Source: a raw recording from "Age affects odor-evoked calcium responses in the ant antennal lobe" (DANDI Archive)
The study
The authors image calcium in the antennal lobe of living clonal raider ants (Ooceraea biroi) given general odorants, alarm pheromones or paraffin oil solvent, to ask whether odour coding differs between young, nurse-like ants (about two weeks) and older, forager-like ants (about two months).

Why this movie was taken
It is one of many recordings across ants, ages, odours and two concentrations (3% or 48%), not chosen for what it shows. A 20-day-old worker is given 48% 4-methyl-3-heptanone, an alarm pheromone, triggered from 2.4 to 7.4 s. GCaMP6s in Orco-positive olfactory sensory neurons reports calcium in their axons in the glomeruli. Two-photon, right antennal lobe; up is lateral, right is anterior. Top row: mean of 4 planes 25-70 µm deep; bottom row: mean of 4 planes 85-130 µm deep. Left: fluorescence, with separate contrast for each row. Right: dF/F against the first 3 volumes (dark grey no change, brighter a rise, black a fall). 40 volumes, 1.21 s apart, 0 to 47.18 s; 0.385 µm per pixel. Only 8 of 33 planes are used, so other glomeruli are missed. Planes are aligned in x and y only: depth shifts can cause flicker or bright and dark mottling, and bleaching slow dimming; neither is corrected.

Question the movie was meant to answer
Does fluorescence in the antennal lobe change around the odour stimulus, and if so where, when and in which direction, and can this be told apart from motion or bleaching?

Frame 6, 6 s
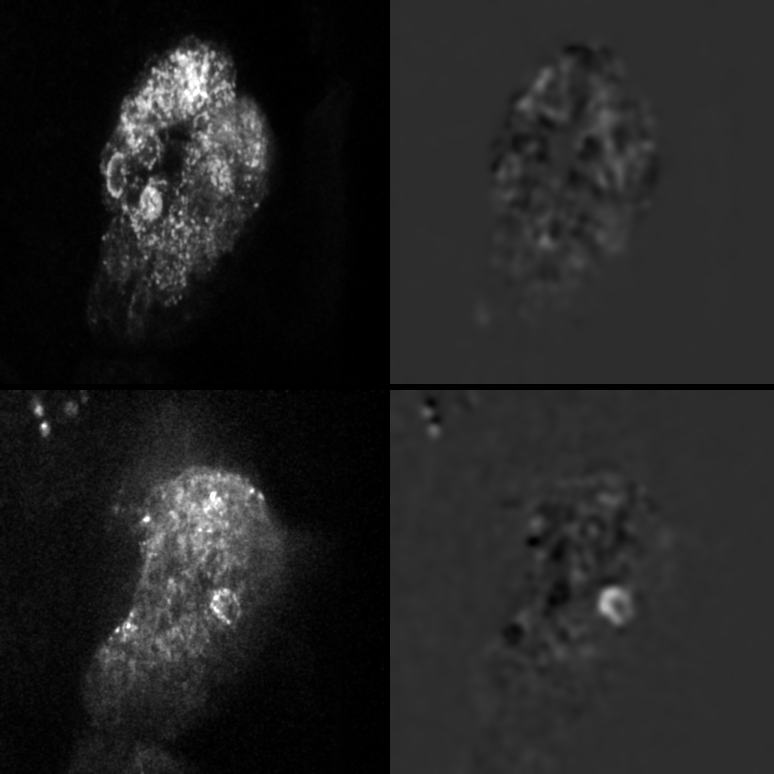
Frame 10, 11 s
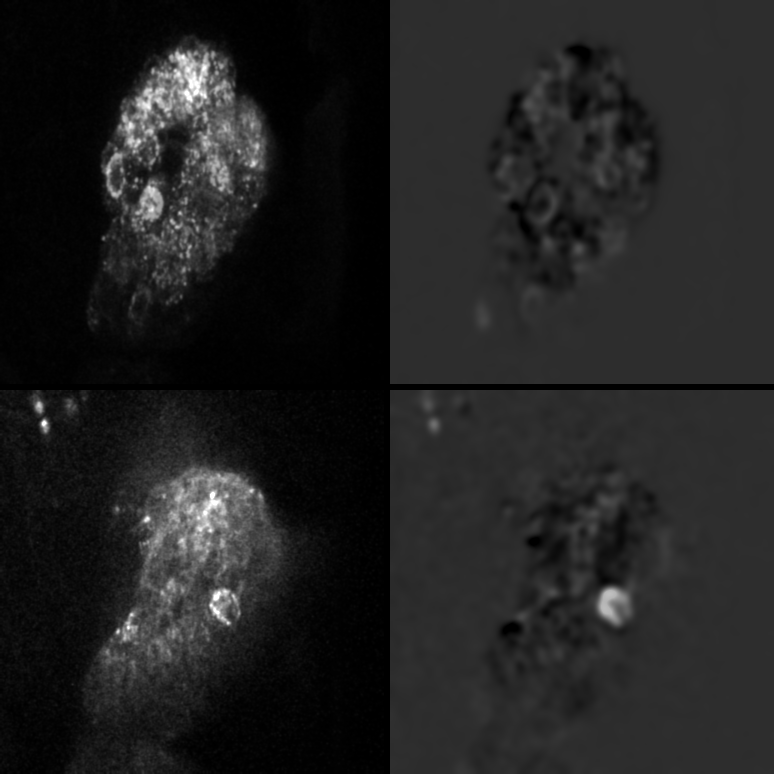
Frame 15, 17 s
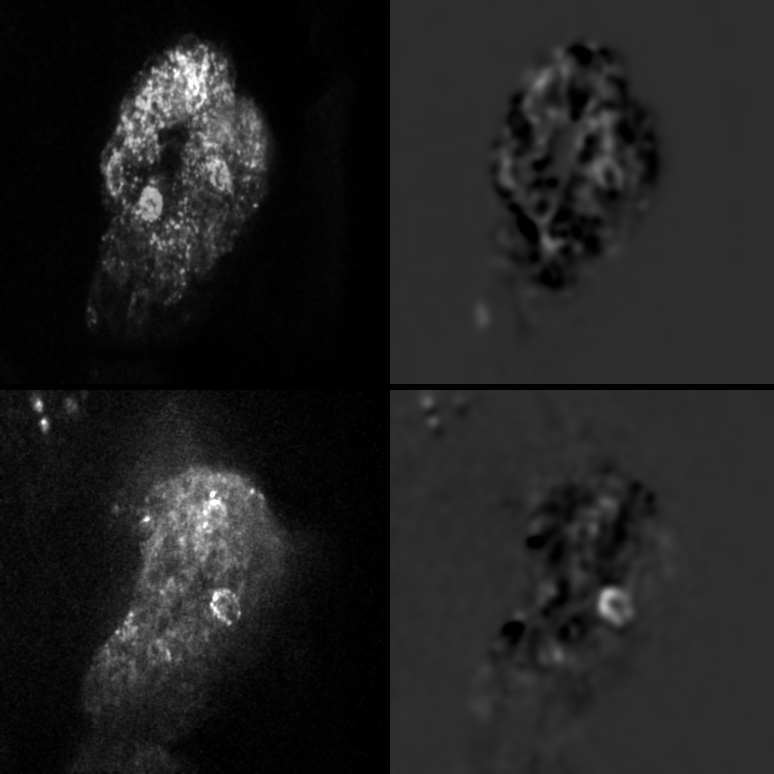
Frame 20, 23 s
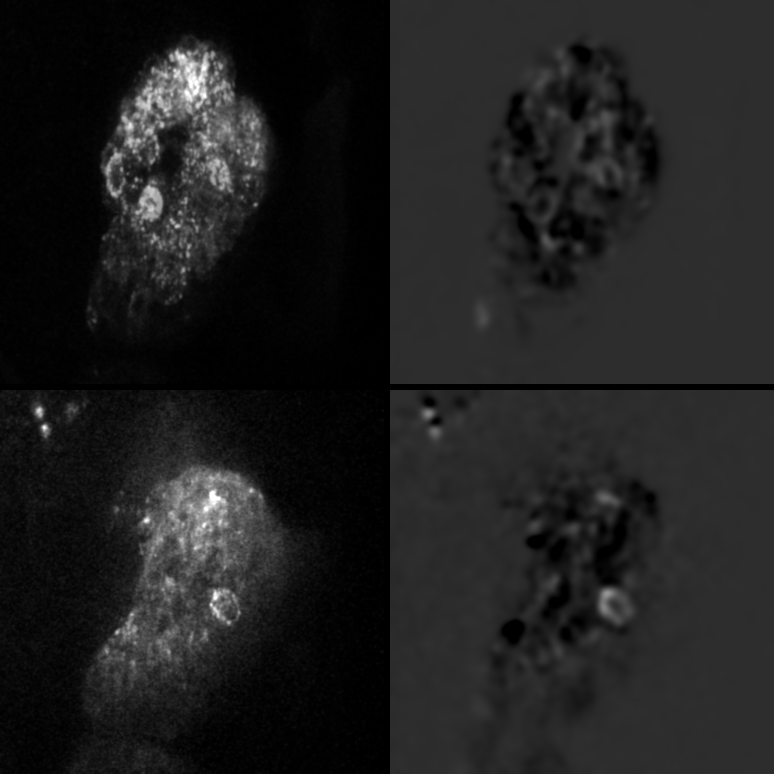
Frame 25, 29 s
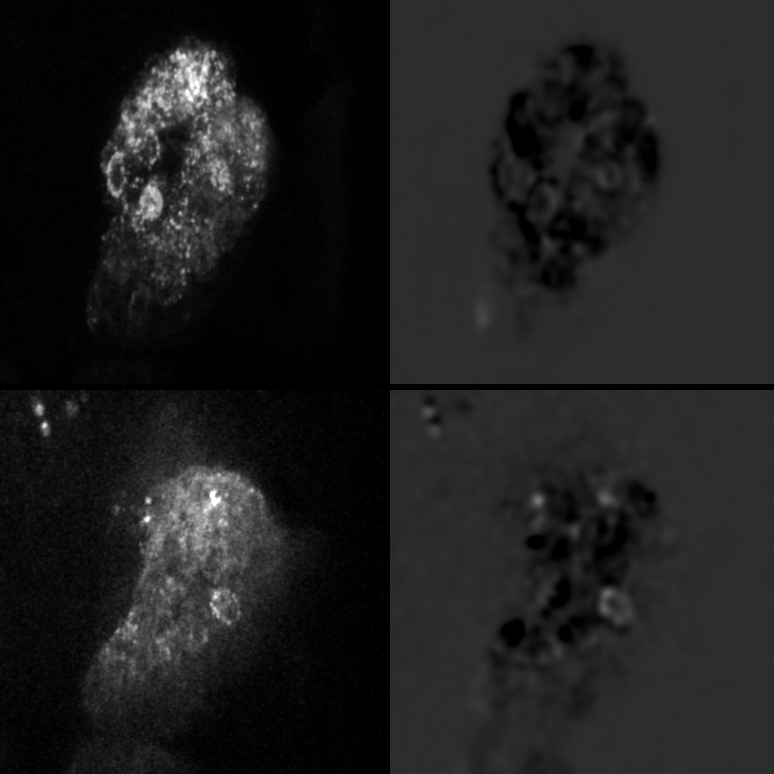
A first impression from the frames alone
One alarm-pheromone-recruited glomerulus keeps its signal far beyond the stimulus. Seen: dF/F shows a faint arc at about 4 s, a ring by 5 s and a near-solid disc at 8-13 s. A thinning ring is still present at 35-36 s, although the trigger ended at 7.4 s. Established: GCaMP6s decays over seconds, so sensor kinetics alone are unlikely to give a tail this long. Inference: lingering pheromone, continued firing of the sensory neurons or slow calcium removal from the terminals could prolong it. The glomerulus is hardly outlined at 0 s but still outlined at 47 s with little dF/F excess, so a lasting depth offset probably adds to the late part.

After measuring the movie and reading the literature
Ant alarm-smell signal outlasts the odour puff
In a young ant's brain, the nerve endings of one glomerulus light up during a 5-second puff of alarm pheromone and fade over tens of seconds, as does a glomerulus in a second ant, but other spots fade faster, the cause is unmeasured, and similar tails are already known in flies.

What cannot be tested comes first: no odour-clearance record, spikes, solvent trial, low dose or full depth stack is available, so the cause of the tail is open.

Sensory neurons sharing a receptor send their axons to one glomerulus. In this 20-day-old ant a deep anterior glomerulus answers 48% 4-methyl-3-heptanone. It rises clearly at 4.8 s, peaks at raw dF/F 0.62 at 8.5 s, and falls to half at 20.6 s raw or 29 s against its surroundings. None of 156 patches elsewhere matches it at 17-22 s (0.18 against 0.50); by 33-36 s some do (0.25 against 0.22). Ring shape lasts longer: its amplitude is 0.45 at 35 s against at most 0.18 in 112 other patches, but it settles near 0.35 and never returns to zero. The reader's late ring is real as an image, and its last part is probably partly a changed view, since structure elsewhere also changes. The disc-to-ring change belongs mostly to display smoothing.

The ring appears in 2 of 2 pheromone trials of this ant and 0 of 1 ethylpyrazine trial, which contains a sharper jolt. The repeat is weaker in raw signal, with a late plateau that depth may dominate. A deep glomerulus in another ant falls to half at 23 s; the third ant is equivocal because its spot lies on a moving lobe edge. That is 2 of 3 ants.

Slow decay is not universal. Of 6 spots found by one rule across four pheromone movies, 4 halve at 22-29 s, including two sightings of this glomerulus and the moving edge, and 2 are half gone by 13.3 s, one in this movie. The rule also flagged one spot in each non-pheromone movie; one follows the jolt, the other is unresolved.

A 5 s pulse with an assumed 2 s sensor decay cannot give this curve; it needs decay of 10-25 s or input for 17-25 s. Lingering odour, continued firing and slow terminal calcium remain possible. Unequal decay within one ant argues mildly against lingering odour alone.

The paper captions time series for six glomeruli and sums frames 6-40, so such tails are probably plotted, but its text discusses decay only for 3-hexanone. In flies, 5 s of odour gives terminal calcium lasting 40-90 s (PMC3226658). What is left as new is an ant and alarm-pheromone instance, in one glomerulus, of unmeasured cause.

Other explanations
1. Depth shift bringing a resting glomerulus into view. For: no outline at 0 s, outline at 47 s; ring amplitude plateaus near 0.35 here and stays 0.55-0.76 over the last 10 frames of the repeat; structural correlation falls; raw rise in the repeat only 0.20. Against: stimulus-locked rise in 2 of 2 trials; ring amplitude falls by about two thirds here; the ethylpyrazine movie has a sharper jolt without the ring. As main cause 0.06; as contributor after about 33 s 0.8; in the repeat's late part it may dominate.

2. Bleaching correction making the tail. For: raw is at baseline by 35 s while corrected is 0.2. Against: raw alone is 0.33 at about 20 s. Main cause 0.03.

3. GCaMP6s kinetics alone. Against: needed tau is 10 s or more. Sensor decay of seconds is established knowledge and 2 s was assumed, not measured; saturation could lengthen it. 0.05.

4. Late odour delivery. The paper's 3 s delay makes the true offset uncertain by 1-3 s; onset near 4.8 s allows no more. As whole cause 0.03.

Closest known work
Nearest: PMC3226658 (passages read). Fly sensory-neuron axon terminals, GFP-aequorin, 5 s odour; first responses last about 40-90 s depending on odour and are shortened by blocking intracellular calcium stores. Same: compartment, pulse length, tail of tens of seconds. Left as new: only that it occurs in an ant, in one glomerulus, with an alarm pheromone.

PMC5960692 (passages read): fly axon terminals with on, off and prolonged classes and PID-measured sharp pulses; most positive responses fell rapidly and returned to baseline within 20 s of recording. Same: prolonged post-odour terminal calcium as a class. Differs: shorter tails, clean clearance.

PMC4735300 (passages read): fly receptor Or42b, 0.5 s of certain odours gives tonic spiking for minutes. Differs: spikes, fly, non-pheromone odours.

PMC6581506 (passages read): fly; terminal calcium sustained relative to antennal firing; slow decay outlasting the stimulus in some glomeruli at certain concentrations.

PMC11265976 (opened): same data, persistence of this response not discussed.

The companion ant study (Hart et al. 2023) could not be opened under the id tried. PMC13733831 (tried, no match).

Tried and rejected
A first automatic peak search picked bright debris or lobe edges in several movies and was replaced by checked ROIs and a thresholded search. Rejected on checking: the claim that slow decay is shared by all strongly driven glomeruli (2 of 6 spots half gone by 13.3 s); the claim that 16044559 is a clean repeat (moving lobe edge); and the claim that the ring at 35-36 s cannot be separated from background, which is true for brightness but not for ring shape. Decay fits with a free offset failed in the repeat trial and dim spots, so half-fall times are quoted. In 16036573 the annulus itself responds, so the raw trace is used.

Projection and averaging: each row is a mean of 4 planes 15 um apart, so resting planes dilute dF/F and a shift in depth can fade a ring in or out; glomeruli between planes are missed. This can produce the late plateau, but not readily a ring rising at 4.8 s in two trials. The whole recording is shown, so excerpting is not a factor. Full 3D correction was impossible.

